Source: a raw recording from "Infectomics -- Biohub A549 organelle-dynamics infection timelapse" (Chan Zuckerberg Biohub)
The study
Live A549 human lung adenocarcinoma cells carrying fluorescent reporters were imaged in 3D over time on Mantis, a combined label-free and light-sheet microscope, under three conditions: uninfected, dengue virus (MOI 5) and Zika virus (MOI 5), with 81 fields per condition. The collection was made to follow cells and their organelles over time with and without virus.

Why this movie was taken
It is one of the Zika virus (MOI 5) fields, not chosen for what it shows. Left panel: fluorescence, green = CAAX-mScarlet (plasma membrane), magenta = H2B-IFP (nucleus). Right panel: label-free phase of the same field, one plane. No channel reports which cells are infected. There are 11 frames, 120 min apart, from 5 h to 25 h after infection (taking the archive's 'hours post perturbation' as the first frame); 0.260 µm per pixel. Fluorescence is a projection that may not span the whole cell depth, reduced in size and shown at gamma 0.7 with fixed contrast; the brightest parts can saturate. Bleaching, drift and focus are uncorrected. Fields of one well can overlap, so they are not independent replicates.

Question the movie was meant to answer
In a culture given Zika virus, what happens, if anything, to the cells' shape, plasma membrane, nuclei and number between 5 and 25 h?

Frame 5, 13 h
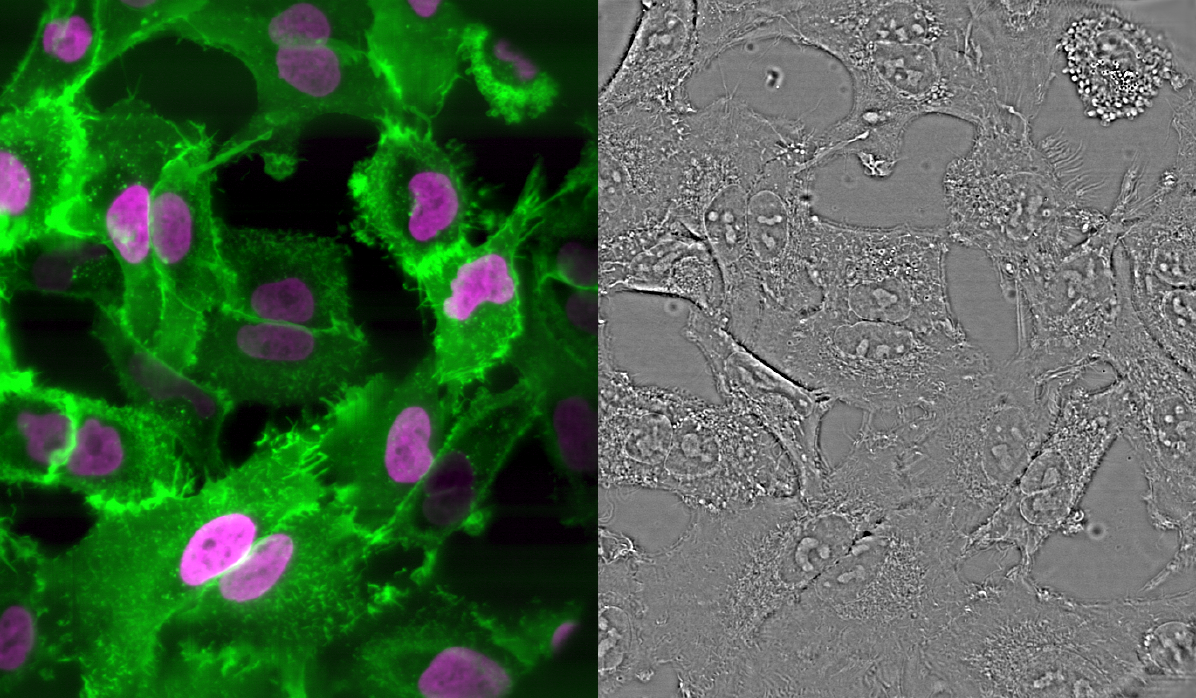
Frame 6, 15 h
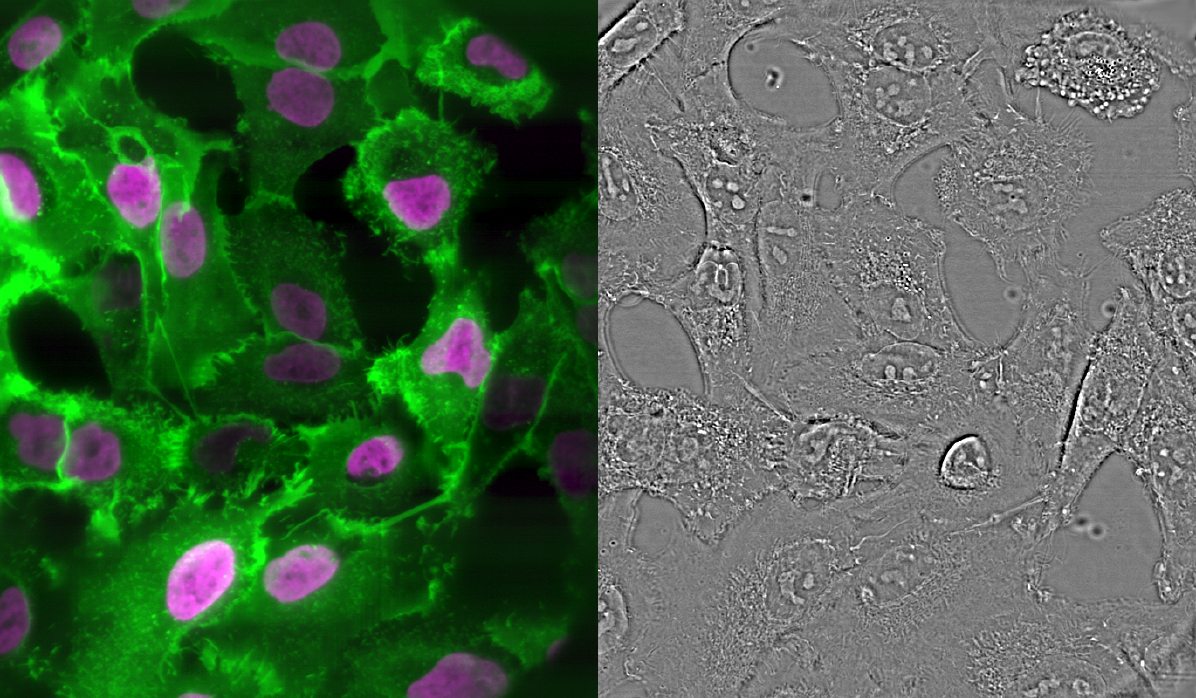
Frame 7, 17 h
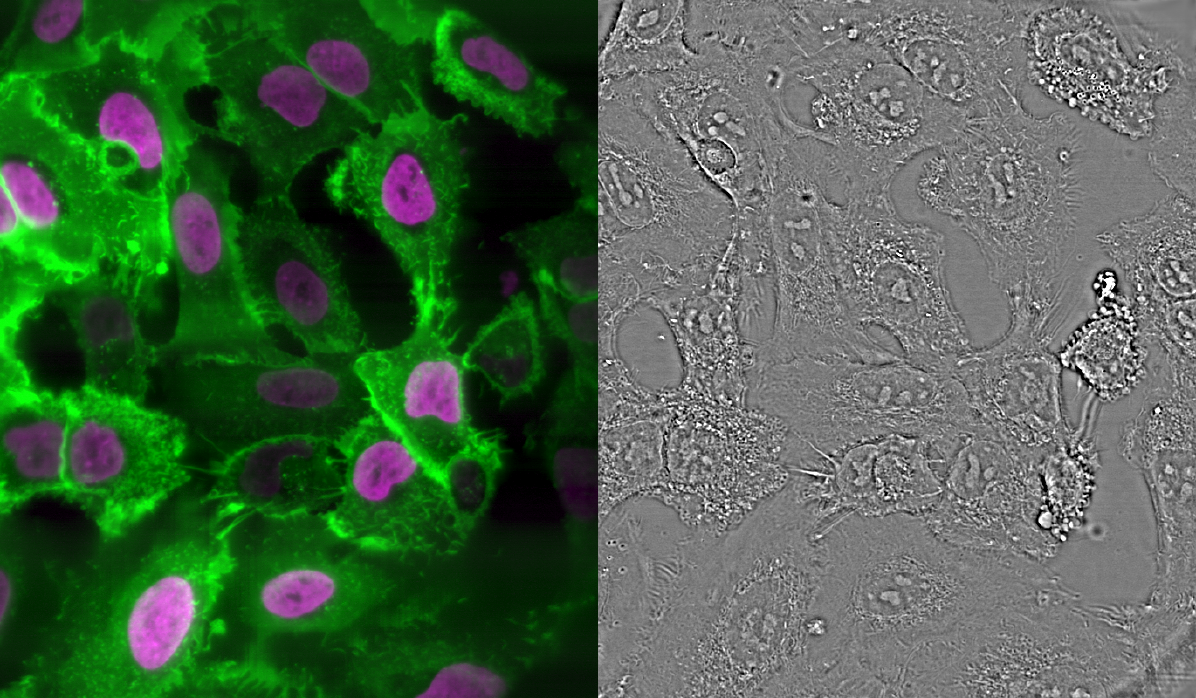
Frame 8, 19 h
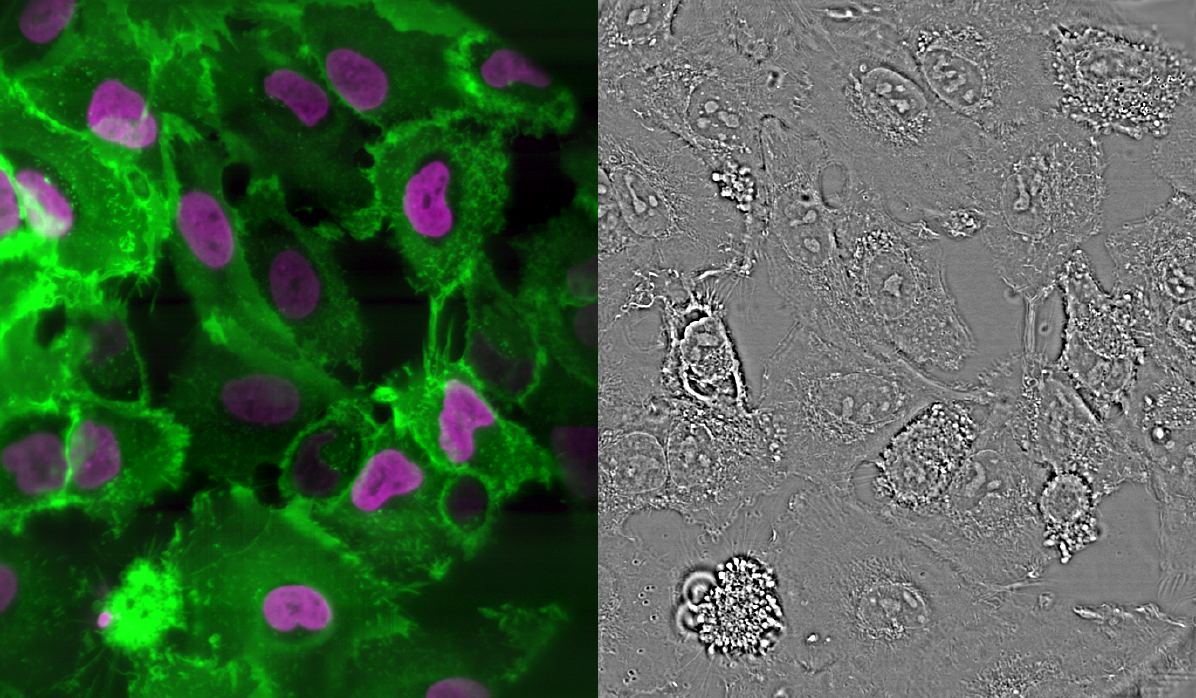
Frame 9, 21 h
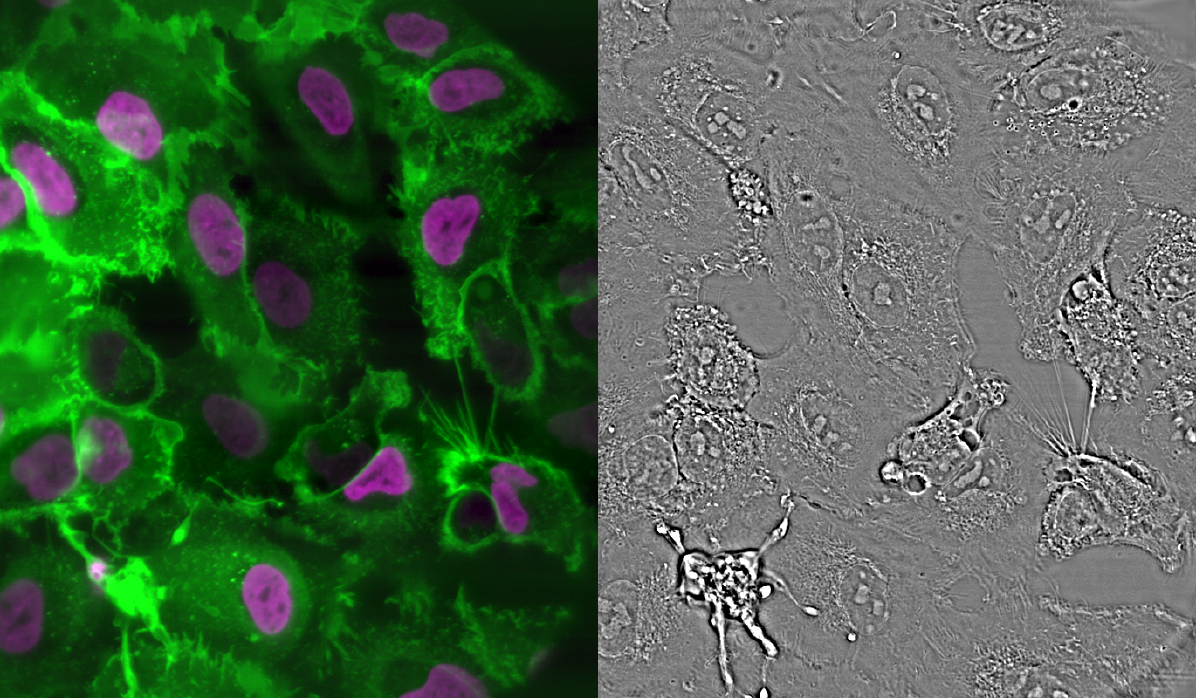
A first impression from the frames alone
A nucleus drawn into a tail at 13 h becomes a lasting hook around CAAX puncta, and the cell ends thick and granular. Seen: the nucleus is stretched with a tail at 13 h as the cell moves into a narrow gap, curves around a puncta-rich zone from 15 to 21 h, and stays notched while the cell remains compact. Most other bent nuclei recover within 2-4 h. Established: in A549, Zika replication vesicles can gather at the microtubule-organizing centre, which also hosts endosomes and Golgi. Inference: a stiff juxtanuclear compartment, viral or normal, could hold the bend, or squeezing during migration could have damaged the nucleus and started the decline.

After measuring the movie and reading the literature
A newly divided cell's bent nucleus stays bent
In a Zika-treated culture, one cell that had very probably just divided kept a hook-shaped nucleus beside a patch of small membrane spots for at least six hours and was still notched at the end, but milder or similar lasting bends after division also occur without Zika, so the cause cannot be told from this movie.

What cannot be tested comes first: no channel shows infection, the zone in the notch has no identity marker, and nothing was perturbed. The cause of the bend is therefore open.

The bent nucleus itself is real. It is one cell, in one of six movies. It is drawn into a tail at 13 h while its cell is stretched between neighbours, is hooked at 15-21 h (solidity 0.83-0.78) and notched at 25 h (0.72), in a cell granular from 19 h. H2B, the dark outline in CAAX and single-plane phase agree at 15-17 h, so projection alone does not explain it, though projection could have placed the puncta in the notch. Puncta there are denser than over the nucleus, but not denser than in other perinuclear cytoplasm.

Its history matters. One dim nucleus at 9 h becomes two at 11 h, each about half the area; the hooked cell is very probably a new daughter. Both sisters have tails at 13 h. The sister recovers at 15-21 h, then is notched and granular at 23-25 h. Puncta are present before the hook.

Bends after division also occur without Zika. One uninfected daughter is notched from 11 to 19 h, and a dengue-field cell in mitosis at 5 h has a crescent nucleus from 7 h, measured to 17 h. That timing favours ordinary shaping by the centrosome/Golgi/endosome zone and cell stretching.

Other measurements lean the other way. The uninfected notch is shallower where cleanly measured (0.90 at 19 h, 0.95 at 21 h) and its cell stays smooth. Among automatically found and eye-accepted divisions, 3 of 6 Zika daughters fell below 0.85 at some time against 0 of 6 uninfected. The sample is tiny, two of the three are sisters, follow-up is unequal, and the search missed a notched uninfected daughter. Phase granularity rises in this field and not in the three control fields.

I therefore put ordinary post-division shaping at about 50% and a Zika compartment that makes or prolongs the bend at about 37%. The latter is already in print in another form: Zika viroplasms make neighbouring nuclei bean-shaped in astrocytoma cells (PMC8699624), and vesicles gather on one side of the nucleus in A549 (PMC13288479). Squeezing damage is less likely because the sister recovered first. What is left as new is one live case timed from a likely division. Recording division times, then staining dsRNA, pericentrin and Golgi in the same cells across conditions, would decide.

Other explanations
1. Zika replication compartment making or prolonging the bend, about 37%. For: Zika viroplasms in another cell type hold the centrosome and make the nucleus concave and bean-like; one-sided Zika vesicles in about 80% of infected A549 at 24 h; late notching of the sister after 6 h of recovery, and of a second dim pair, in granular cells; 3 of 6 against 0 of 6 above; field phase SD rises 28.8 to 43.2 here, against no sustained rise in two uninfected fields and the dengue field. Against: tail and hook begin at 13-15 h, when only 23% of infected astrocytoma cells had mature viroplasms at 12 h; puncta came earlier; bends occur without virus; no channel shows infection.
2. Squeezing damage starting a decline, about 10%. For: the tail appears while the cell is stretched in a gap. Against: the sister had a tail, recovered for 6 h or more, and still became granular. No rupture reporter.
3. Abnormal mitosis or a stressed dim-H2B lineage, about 3% alone. An uninfected cell with micronuclei kept a lobed nucleus from 13 to 25 h. Low H2B is not evidence of infection.

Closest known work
Nearest: PMC8699624 (opened in passages). Zika viroplasm beside the nucleus in SNB19 astrocytoma cells, associated with centrosome and Golgi MTOC; 'the nucleus is typically distorted into a concave bean-like shape'; mature viroplasm in 23% at 12 h, 79% at 24 h; the text cites Figure 1 and Movie S1 for this. Same: concave nucleus facing a juxtanuclear compartment. Differs: other cell type, infection proved, ER marker, no division history. Left as new: only one live A549 case timed from a likely division, with infection unknown.
PMC13288479 (opened in passages): one-sided replication vesicles in about 80% of Zika-infected A549 by 24 h, with aggresomes; no nuclear-bending match in the passages read.
PMC13517270 (opened in passages): NS3 alone makes a similar compartment; no bent-nucleus statement in the passages read.
PMC10754076 (word search only): perinuclear main flavivirus compartments; no match for nuclear-shape words.
Not opened, openings only: PMC7577492 (plastic nuclear deformation in confined migration); PMC4350100 (post-mitotic nuclear lobulation after YB-1 loss).

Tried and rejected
Tracks with solidity below 0.92 for at least 3 frames: 4, 5, 2 in three Zika fields, 0 and 5 in two uninfected, 2 in dengue. Many are touching nuclei, so these are not rates.
Automatic division search: 15 candidates, of which I accept 6 outside dengue by eye (main at 7 and 11 h; B_4_002004 at 19 h; B_2_001000 at 11 and 15 h; B_2_003007 at 21 h, pair at (471,68)/(379,120)). Most others are already paired nuclei separating in the segmentation, and some later tracks jump to neighbours; the second main 7 h daughter is mistracked from about 13 h, so its later values are not counted. The search missed the uninfected notched pair, the dengue mitosis and the second Zika dim pair.
Manual-seed split of the uninfected pair worked cleanly only at 19 and 21 h; 13-17 h contours include or lose pieces, and 11, 23 and 25 h failed, so depth there is by eye. The similar values in a check (0.49-0.54) are merge artefacts.
Late small areas of the second Zika pair may be under-segmented. CAAX enrichment in the notch over other cytoplasm was not supported. The rise in field granularity compares single fields, not infected cells.

